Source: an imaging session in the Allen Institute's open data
# Visual cortex in a mouse that quit the task and kept running

Thirteen minutes into an hour of training, this mouse answered her sixteenth image change in a row, drank her reward and gave up. She answered one of the next 262 changes, probably by accident. Yet she did not settle down. She ran on at about 50 cm/s while the same pictures flashed beside her. Losing interest and ceasing to move can be hard to tell apart, and here they separated while 3,812 neurons in her primary visual cortex (V1) were being watched.

V1 went on reporting the changes she ignored, although its response to repeated pictures shrank. A pause of a second or two reshuffled the cells that stood for an image, most completely about 240 µm down. And when she stopped to drink an earned reward, the next flash lost about three-quarters of its response.

## The circuit and the experiment

In the textbook circuit, the thalamus delivers the retinal image mainly to layer 4 of V1. Layer 4 drives layers 2/3 above it, and these drive layer 5 below and other cortical areas. Inhibitory cells and inputs carrying movement and arousal signals regulate each stage.

This five-month-old female ran on a disc with her head fixed under a two-photon microscope. She carried a fast calcium indicator, jGCaMP8s, concentrated in the cell bodies of neurons of all types. Most recorded cells are therefore presumably excitatory, with inhibitory cells mixed in unmarked. Eight planes, stacked from 45 to 318 µm deep in one column 400 µm wide, were each imaged 9.5 times a second. Activity is given as the percentage change in fluorescence (ΔF/F) or as "firing", an estimate of spiking drawn from that fluorescence.

She was at an early stage of training with natural images. One of eight photographs flashed for 250 ms every 750 ms and repeated until another replaced it. Licking after a change earned water. Grey screens came before and after the task, and a short film closed the session. Every measurement below comes from this one session. No record of the eye was available, which limits several of the explanations.

## V1 keeps reporting changes that the mouse ignores

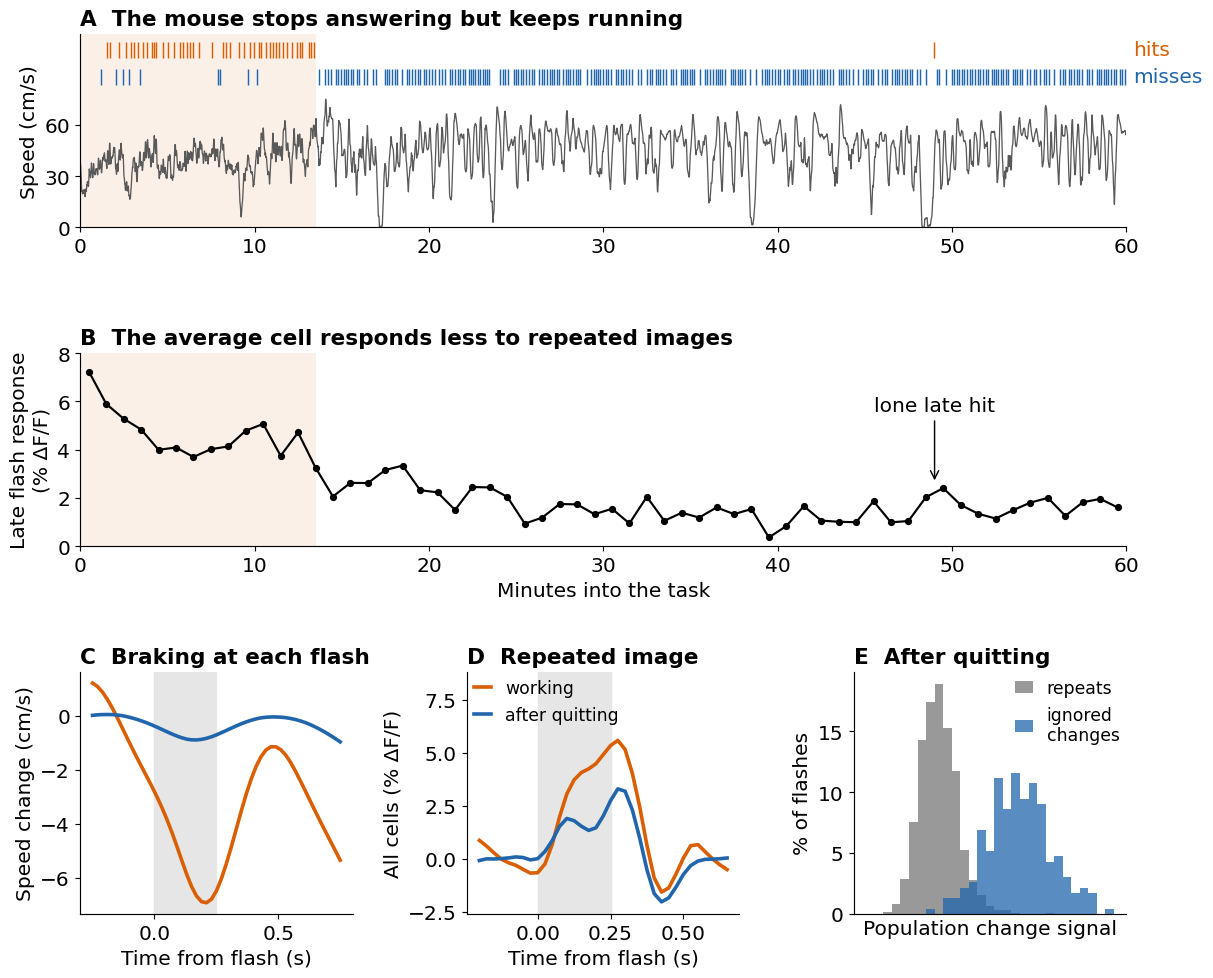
While working (shaded in A and B), the mouse caught 45 of 54 changes, licking after a median of 0.50 s. Even on flashes she did not answer, she slowed by 5.6 cm/s in time with the image, as if preparing to stop (C). After she quit, having received only 0.34 ml of water, this braking shrank to 0.7 cm/s. Her median speed rose from 41 to 51 cm/s, close to the pace she had kept before the task began.

The cells strongly driven by a new image hardly noticed. They rose by 47% ΔF/F at a change while she worked, and by 42% in the last 34 minutes. A weighted sum of the whole population, tested on trials it had not seen, picked out 83% of the 233 changes that arrived while she ran after quitting. It mistook only 1% of repeats for changes (E). It did somewhat better during work, finding 96% of changes with 3% false alarms. It could not anticipate a change from the preceding flash.

This signal did not explain her false alarms during work. It was no larger on 50 repeats that drew a mistaken lick than on repeats she let pass. So the evidence for a change stayed available in V1, and the failure to act on it probably arose downstream. This fits the proposal that synaptic depression, which needs no effort from the animal, supplies the short memory this task requires (Hu and colleagues, PLoS Computational Biology, 2021; PMC8480767).

## The response to repeated images thins after quitting

The wider population did change. With image, speed and number of repeats roughly matched, the average cell's response 150–250 ms into a repeated flash fell from 4.6% to 1.4% ΔF/F between work and the last 34 minutes. The earlier part of the response fell somewhat less, by about half. A response that had kept climbing through the flash now sagged in the middle (D). Responses weakened significantly in 21% of cells and strengthened in 1.5%.

Strong responses to a well-matched image lost only 14%. The many weak pairings of cell and image, which together had added a small positive response, now summed to zero. The shift also differed with depth. In the upper four planes, firing during the flash fell by 31%. In the lowest three it fell by 11%, while firing in the grey gaps rose by 30%. Activity thus became less concentrated on the moments when a picture was present.

Time alone may explain part of this. The response was already falling in the first few minutes, and it kept sliding for about ten minutes after she quit (B). But after that opening decline it held steady, and its sharpest later drop came as she gave up, from 4.3% in the four minutes before to 2.6% in the four after. It rebounded to about 4% for some 20 flashes at her lone late hit, but this is poor evidence of renewed interest. That hit was a single touch of the spout at the end of a 45-second halt, she did not drink, and an equally large rebound occurred without licking.

My guess is that a working brain prolongs each visual response through feedback or neuromodulation, allowing weakly driven cells to join in. Arousal could do this as well as attention could, and a change in pupil or gaze might contribute. Running speed cannot account for it.

## The upper cells respond rarely and favour what is new

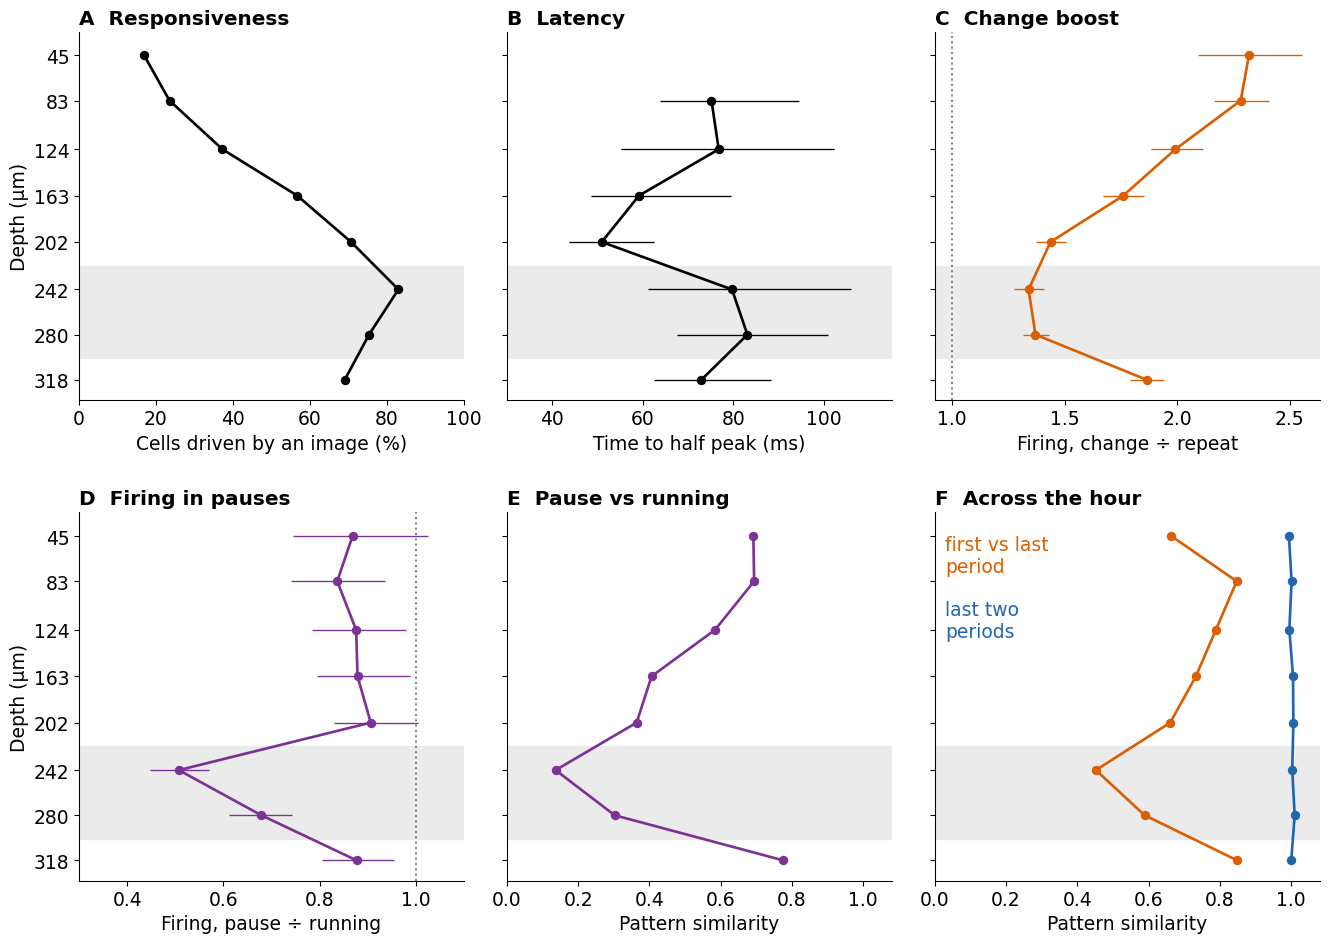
Overall, 57% of cells were driven by at least one image, meaning a reliable rise of more than 5% ΔF/F. With scrambled flash times, 0.1% passed the same test. The share climbed from 17% at 45 µm to 83% at 242 µm (A). The film gave the same gradient, with reliable responses in 45% of cells at 83 µm and 91% at 242 µm. Repetition steepens the gradient, since on first flashes alone the shares at those two depths were 37% and 64%. Upper cells were also choosier. In the top three planes, 54% of driven cells answered just one image, against 32% lower down. Responsiveness to gratings is known to increase with depth too (eNeuro, 2020; PMC7092962).

The earliest responses came from 202 µm, where strongly driven cells reached half their peak in a median of 51 ms. Cells at 163 µm took 59 ms, and those in the other planes from 83 µm down took 73–83 ms (B). This suggests that thalamic input arrives near 200 µm on this recording's depth scale, which is shallower than expected for layer 4. The sheet at 242–280 µm, shaded in the figure, could then be lower layer 4 or the top of layer 5. Cell bodies widen from about 10 µm at 242 µm to 12 µm in the deepest plane, as expected on entering layer 5. These layer names are inferences.

Sensitivity to change ran opposite to responsiveness (C). Even after the mouse had quit, cells at 83 µm fired 2.3 times as much to a new image as to a well-repeated one. The ratio was only 1.3–1.4 at 202–280 µm, and rose again to 1.9 at 318 µm. One exposure did most of the work. By the second flash of an image, strongly driven cells were down to 36% of their first response at 83 µm, but kept 87% at 280 µm. Lingering calcium makes these sizes uncertain, though the upper cells kept their larger boost even with no allowance for it.

The likely mechanism is adaptation that accumulates across successive synapses, with a high threshold in upper cells magnifying each loss of input. A preprint using rare gratings similarly places early adaptation in layer 4 and a later response to deviants in layers 2/3 (bioRxiv, 2023; PMC10153128). The larger boost did not make upper cells better detectors, however. A hundred cells from any depth distinguished changes about equally well.

## A brief pause reshuffles the code, most at middle depths

After quitting, the mouse often halted briefly without licking, typically for 1.5 s. Across 162 flashes that fell within such pauses, most planes lost only 9–16% of their firing. The plane at 242 µm lost 49%, and the one at 280 µm lost 32% (D).

These totals hide a larger and more widespread change in which cells fired. Pattern similarity measures whether the same cells favour the same images in two conditions. It is a correlation corrected for trial-to-trial noise, so 1 means an unchanged code and 0 an unrelated one. Between pausing and running it was 0.69 at 83 µm and 0.78 at 318 µm. It was about 0.4 or less in all four planes from 163 to 280 µm, and just 0.14 at 242 µm (E). At that depth, the cells that answered an image best during running lost about 80% of their firing in a pause, and other cells answered instead, more weakly. The switch took about a second.

The steadiness at the top and bottom rested on a minority of strongly tuned cells. These kept a similarity of 0.69 in the top three planes and 0.86 in the deepest, against 0.12 for their counterparts at 242 µm. Weakly tuned cells changed their preferences at every depth, with similarities of about 0.2–0.5.

Movement of the brain is an unlikely cause, because the top and bottom planes moved with the same tissue and their strongly tuned cells kept responding. Closed eyes would have silenced those cells too.

Running is known to alter response strength as early as the thalamus (Nature Communications, 2018; PMC6242985). Acetylcholine, released during movement, boosts responses in layer 5 but not in layers 2/3 (eLife, 2024; PMC11281783), although here the plane likeliest to be layer 5 lost little. Either could contribute to the loss of firing, but turning all responses down would leave the pattern intact. My favoured guess is that her gaze shifted when she stopped. Cells with small receptive fields would then see a different piece of the photograph, while cells that pool over space would keep their preference. If so, some cells gain tolerance to eye position within a hundred or so micrometres of the input layer. A state signal that selects different cells is also possible.

## Preferences drift, stop drifting, and partly come back

Of 1,054 strongly driven cells, only 54% had the same favourite image during work as in the last 13.5 minutes. Noise accounts for some switches, since even between two late periods only 81% kept their favourite. It does not account for the whole shift, since the noise-corrected pattern similarity was 0.71. The depth profile matched that of the pauses (F). At 83 µm, 89% of cells kept their favourite, and at 318 µm, 80% did. At 242 and 280 µm, only 35% did.

This was not a steady wandering. Between minutes 31–45 and the last 13.5 minutes, similarity was 0.99 or higher at every depth. The code moved during the first half hour, most of all around the time she quit, and then held still. The focal planes drifted by no more than about 2 µm.

More surprisingly, the old code had not been erased. When the mouse paused late in the session, the population looked more like its working self from the opening minutes (0.68) than like its running self from the same late period (0.46). At 242 µm the two values were 0.44 and 0.12. A change that partly reverses in about a second is unlikely to be rewiring. It more probably reflects a posture, gaze or brain state that she held while working and revisited when she stopped. Behaviour is known to contribute to apparent drift in visual cortex (eLife, 2022; PMC9481246). Here, how much drift an observer found would have depended greatly on the depth chosen.

## Drinking nearly erases one flash

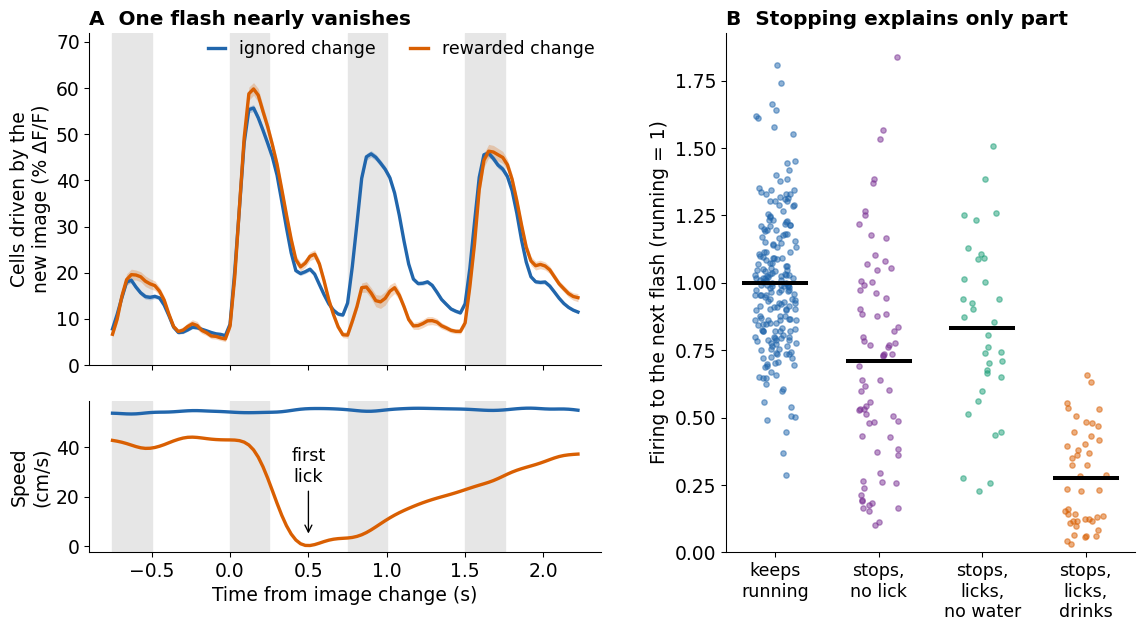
On a rewarded change, the mouse went from about 40 cm/s to a standstill in half a second and began to drink. The next flash arrived about 250 ms after her first lick. The cells tuned to that image fired only 28% as much as they did to the corresponding flash after an ignored change (A). On 44 of 45 rewarded trials, their response fell below the weakest 5% of those comparison responses. Every depth range was affected, including the upper cells that lost little firing in ordinary pauses. One flash later the response was back in full, although she was still licking as she picked up speed.

Adaptation cannot explain the loss, because ignored changes involve the same sequence of images. Stopping explains only part (B). Abrupt stops without licking left 71% of the response. Stops with unrewarded licks, at a similar speed, left 83%. Those unrewarded stops began with nearly as deep a dip in population activity, but it ended about a quarter of a second sooner. Five free rewards in the opening minute, delivered earlier in the flash cycle, left 62%. Loss of focus is an unlikely cause. Just before the lost flash, the most active cells dimmed by 9% while the quietest dimmed by only 1%, as expected if firing had ceased.

Stopping to lick therefore starts the dip, and the arrival of water seems to prolong it just enough to swallow the next flash. The cause could be inhibition in the thalamus or cortex, or an abrupt withdrawal of the drive that accompanies running. It could also be a squint as the water arrives, which cannot be excluded here. In each case, the cortex responds very differently during the first moments of reward than it does one second later.

## A hundred cells name the image

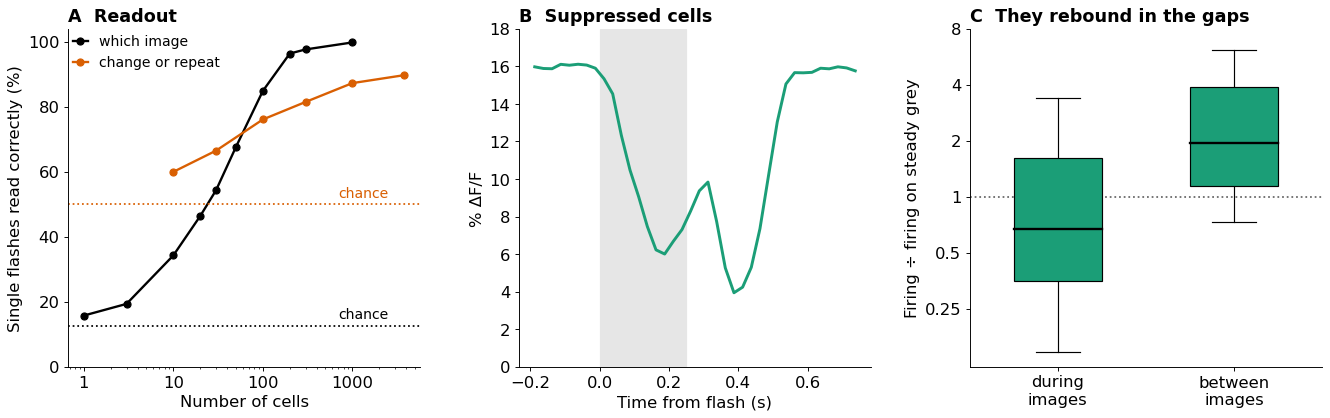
During running, a single flash could be identified among the eight images 34% of the time from 10 randomly chosen cells, 85% from 100 and 96% from 200, where chance is 12.5% (A). Depth mattered. Fifty cells gave 55% at 83 µm, 66% at 242 µm and 88% at 318 µm. The deepest plane, with its many driven cells and steady preferences, carried the most usable code.

Telling a change from a repeat took more cells. After quitting, 100 cells were 76% correct and 1,000 were 87% correct, against a chance level of 50%. The probable reason is that identity is written in which cells fire, whereas change is written in how strongly they fire, and that strength also varies with the animal's state. Indeed, 100 cells predicted 59% of the variance in running speed, and 1,000 predicted 83%. Much of that was the contrast between running and stopping, since within steady running the figures were 17% and 45%.

## Suppressed cells fire in the gaps

About 5% of cells (201) were consistently suppressed by the flashes and driven by none of the images. Their fluorescence dropped by 7% ΔF/F on average, far more than the roughly 1% caused by stray light from the screen. It dropped twice in each cycle, reaching one trough about 190 ms after the image appeared and another about 140 ms after it disappeared (B). Both edges of the flash thus seem to recruit inhibition.

These cells were not just being interrupted in a steady discharge. During images at the end of the task, the median cell fired at two-thirds of its rate on the steady grey screen that followed. In the later part of each gap it fired at twice that rate, and 81% of the cells exceeded their grey-screen level (C). The contrast was weaker at the start of the task, at 0.9 and 1.5 times the preceding grey level. Over a whole cycle, firing was only about a tenth above that on grey. The flashes therefore mainly move these cells' firing into the gaps, perhaps by rebound from inhibition. Their cell type is unknown.

## What this column suggests

The recording shows that depth matters on a fine scale. Cells near 200 µm respond first. Those just beneath respond to many images and adapt little, but their code depends heavily on what the animal is doing. The upper cells respond sparsely and emphasise new images, and the strongly tuned among them, like those in the deepest plane, hold their preferences better. After the mouse gives up the task, the broad, weak part of the response fades but the report of change stays largely intact. Whether the unstable middle depths are following the eye or the state of the brain is the main open question, and a record of gaze during the pauses would go far towards settling it.

